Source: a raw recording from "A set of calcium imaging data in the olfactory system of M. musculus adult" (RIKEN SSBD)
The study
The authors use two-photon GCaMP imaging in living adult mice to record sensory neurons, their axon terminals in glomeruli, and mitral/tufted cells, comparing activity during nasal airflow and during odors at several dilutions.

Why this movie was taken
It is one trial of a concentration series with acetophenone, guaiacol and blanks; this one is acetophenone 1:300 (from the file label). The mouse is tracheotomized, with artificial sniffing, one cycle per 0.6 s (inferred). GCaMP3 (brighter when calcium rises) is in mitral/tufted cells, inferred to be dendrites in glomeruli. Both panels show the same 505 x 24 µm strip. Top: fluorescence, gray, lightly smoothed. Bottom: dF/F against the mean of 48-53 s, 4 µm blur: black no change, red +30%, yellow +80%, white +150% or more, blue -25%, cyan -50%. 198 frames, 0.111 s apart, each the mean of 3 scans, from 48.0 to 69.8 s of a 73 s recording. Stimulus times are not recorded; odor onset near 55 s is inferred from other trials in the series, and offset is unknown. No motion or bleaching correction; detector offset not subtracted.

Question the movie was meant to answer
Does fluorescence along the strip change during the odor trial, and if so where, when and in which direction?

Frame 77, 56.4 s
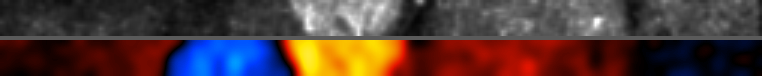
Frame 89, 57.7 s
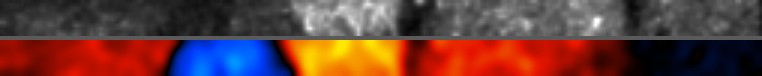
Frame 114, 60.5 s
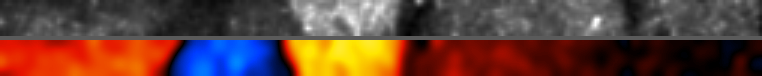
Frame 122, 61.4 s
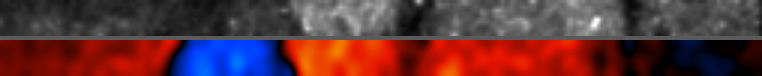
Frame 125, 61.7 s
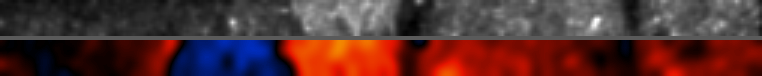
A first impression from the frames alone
A border process seems to join late, hold after its tuft has recovered, then drop quickly. Frames: from 55.2 to about 56.4 s the excited domain tapers away from this corner, but by 57.3 s its edge has filled out to the gap, so the corner seems to be recruited one to two seconds after the tuft. From 62.9 s it stands out, and at 64.2-65.7 s it stays around 25-30% above baseline while the tuft is at or below it. It is weak by 66.0 s and near baseline by 66.6 s, with a faint residue later. Inference: it may belong to a different cell from the main tuft, for example a tufted or local cell with slow recruitment and a plateau-like or persistent depolarization that ends abruptly. A process moving into focus is the main alternative.

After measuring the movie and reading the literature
One branch pulses separately from its surrounding glomerulus
A single thin nerve-cell branch at the edge of an odor-activated cluster brightens now and then without odor, joins about two seconds late in both acetophenone trials examined, and keeps pulsing for seconds after its neighbors have gone quiet.

The tests that would settle identity cannot be run: there is no calcium-independent label, z-stack or traced cell body. What follows concerns one process in one mouse, in five trials.

A glomerulus contains dendrites of several mitral and tufted cells sharing one kind of sensory input, and at low resolution it looks like one unit. The first reader saw a thin line at the edge of the acetophenone-excited tuft that joined late and stayed lit. The pixels confirm this and correct its form.

At acetophenone 1:300 the tuft reaches half its rise at 55.2 s and the process at 57.1 s. At 65 s the process is 144% above baseline and the tuft 5% below; by 67.0 s the process is at +7%. It then returns: there are three episodes, and what the reader called residue is the third, +82% with the tuft at -27%. At 1:2700 the odor response begins about 0.8 s later, and the process again follows by about 2 s, with further episodes after the tuft has recovered. Late recruitment and hold are thus seen in 2 of 2 acetophenone trials and in neither guaiacol trial nor the blank. The lag survives any halo correction tried and the removal of temporal smoothing.

The same line also brightens without odor in 4 of 5 trials: three times in the blank and once or twice before odor in three trials. The main movie shows no such burst. Control positions rarely reach these counts (0-1.2% of 83-85 positions). On-minus-off images show the same thin shape in all five trials.

Focus change is unlikely but not excluded. Shifts are half a pixel or less, a bright dot nearby does not covary, and almost no other structure follows the process. Against this, the process correlates weakly with image match in two movies (-0.35, -0.25).

The best reading is a neurite of one labelled cell, partly independent of its tuft. Only partly: in the blank its correlation with the tuft is 0.39. Cell type, mechanism and a true membrane plateau are untested; spike bursts through slow GCaMP3 would look alike.

The record has no paper text, and the probable source, Iwata et al. 2017, could not be read. The nearest paper opened, PMC6597857, shows that sister tufted cells of one glomerulus differ in timing on the scale of an inhalation. What remains as new is the scale of seconds and the repeated after-episodes, in one process. This is a clear example of a known kind.

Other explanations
1) Process moving into focus (about 5-7%). For: no structural channel; distant image match falls from 0.99 to 0.93-0.98 late; in the blank and guaiacol 1:2700 the process correlates -0.35 and -0.25 with image match, and vertical shift correlates 0.38 (guaiacol 1:8100) and 0.23 (1:300), though those shifts are one 0.25 px grid step. Far-field sharpness correlates -0.27 to +0.11. Against: gap dot r -0.12 to +0.11; almost no other structure follows it; a second flickering spot at x167 is uncoupled, r -0.34 to +0.07.
2) Tuft halo or blur (under 5% for the late phase). For: ROI shows +34% by 56 s, with the tuft. Against: bright when tuft is below baseline; halo weight does not move the lag.
3) Membrane plateau or bistability in that cell (about 25%, inside the main explanation). For: fall in about 1 s. Against: variable heights and durations; spike bursts through slow GCaMP3 fit equally.
4) OFF response as sole cause (under 10%). For: second episode rises from 61.3 s, near inferred offset. Against: first episode begins during odor; bursts occur in the blank.
5) Coincidence of spontaneous bursts with odor (about 5%). Against: same lag in 2 of 2 acetophenone trials, and these episodes last 2.5-4 s against 0.7-1.1 s in the blank. For: only two trials.
6) Sister mitral/tufted cell versus other local cell or passing dendrite: not separable here.

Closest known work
NEAREST OPENED: PMC6597857 (passages). Two-photon calcium imaging with artificial inhalation in mice; sister superficial tufted cells of one glomerulus differ in onset, rise time and duration. Left as new: a single process lagging its tuft by seconds, not tens to hundreds of ms, with repeated post-odor episodes and bursts without odor.
PMC5890244 (opened, passages): sister M/T cells of the M72 glomerulus respond with diverse timing and sign, acetophenone among the ligands; spikes, first sniff only.
PMC3578271 (opened, passages): juxtaglomerular somata with ON, OFF and inhibited responses; about 90% of responsive cells fire without odor; no spontaneous transients in glomerular neuropil.
PMC6175855 (opened, passages): few mitral cells respond to optogenetic drive of one glomerulus; no such delayed process in the passages read.
PMC7244196 (abstract only): infra-slow mitral discharge, accessory bulb.
Mitral bistability and external tufted bursting are established knowledge, not opened here.

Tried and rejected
Single plateau with one abrupt end: rejected, it returns at 67.5-69.4 s. Frame duplication: none. Drift, bleed-through: do not explain it. Shared cause with the x167 spot: no consistent coupling. First draft counted five blank bursts; at a uniform criterion three remain. First draft also implied spontaneous bursts in every trial; the main trial has none before odor. Guaiacol 1:2700 has a small event at 62.8 s (27%, near the criterion), not read as an odor response. Five control columns in the blank had two or more events (x140-144 in and beside the dark gap, x210, x218), so low-baseline or other active sites can pass there. Guaiacol suppression of bursts: counts too small. Registration script failed, replaced. File 25 was not available.
Processing: each frame averages three scans (0.11 s) and the picture is lightly smoothed; my five-frame mean adds about 0.55 s of blur. Unsmoothed traces give the same lag of 1.9-2.1 s, so averaging did not make it. The excerpt (48-69.8 s) limits the pre-odor count. Unsubtracted detector offset affects percentages, not timing or sign.

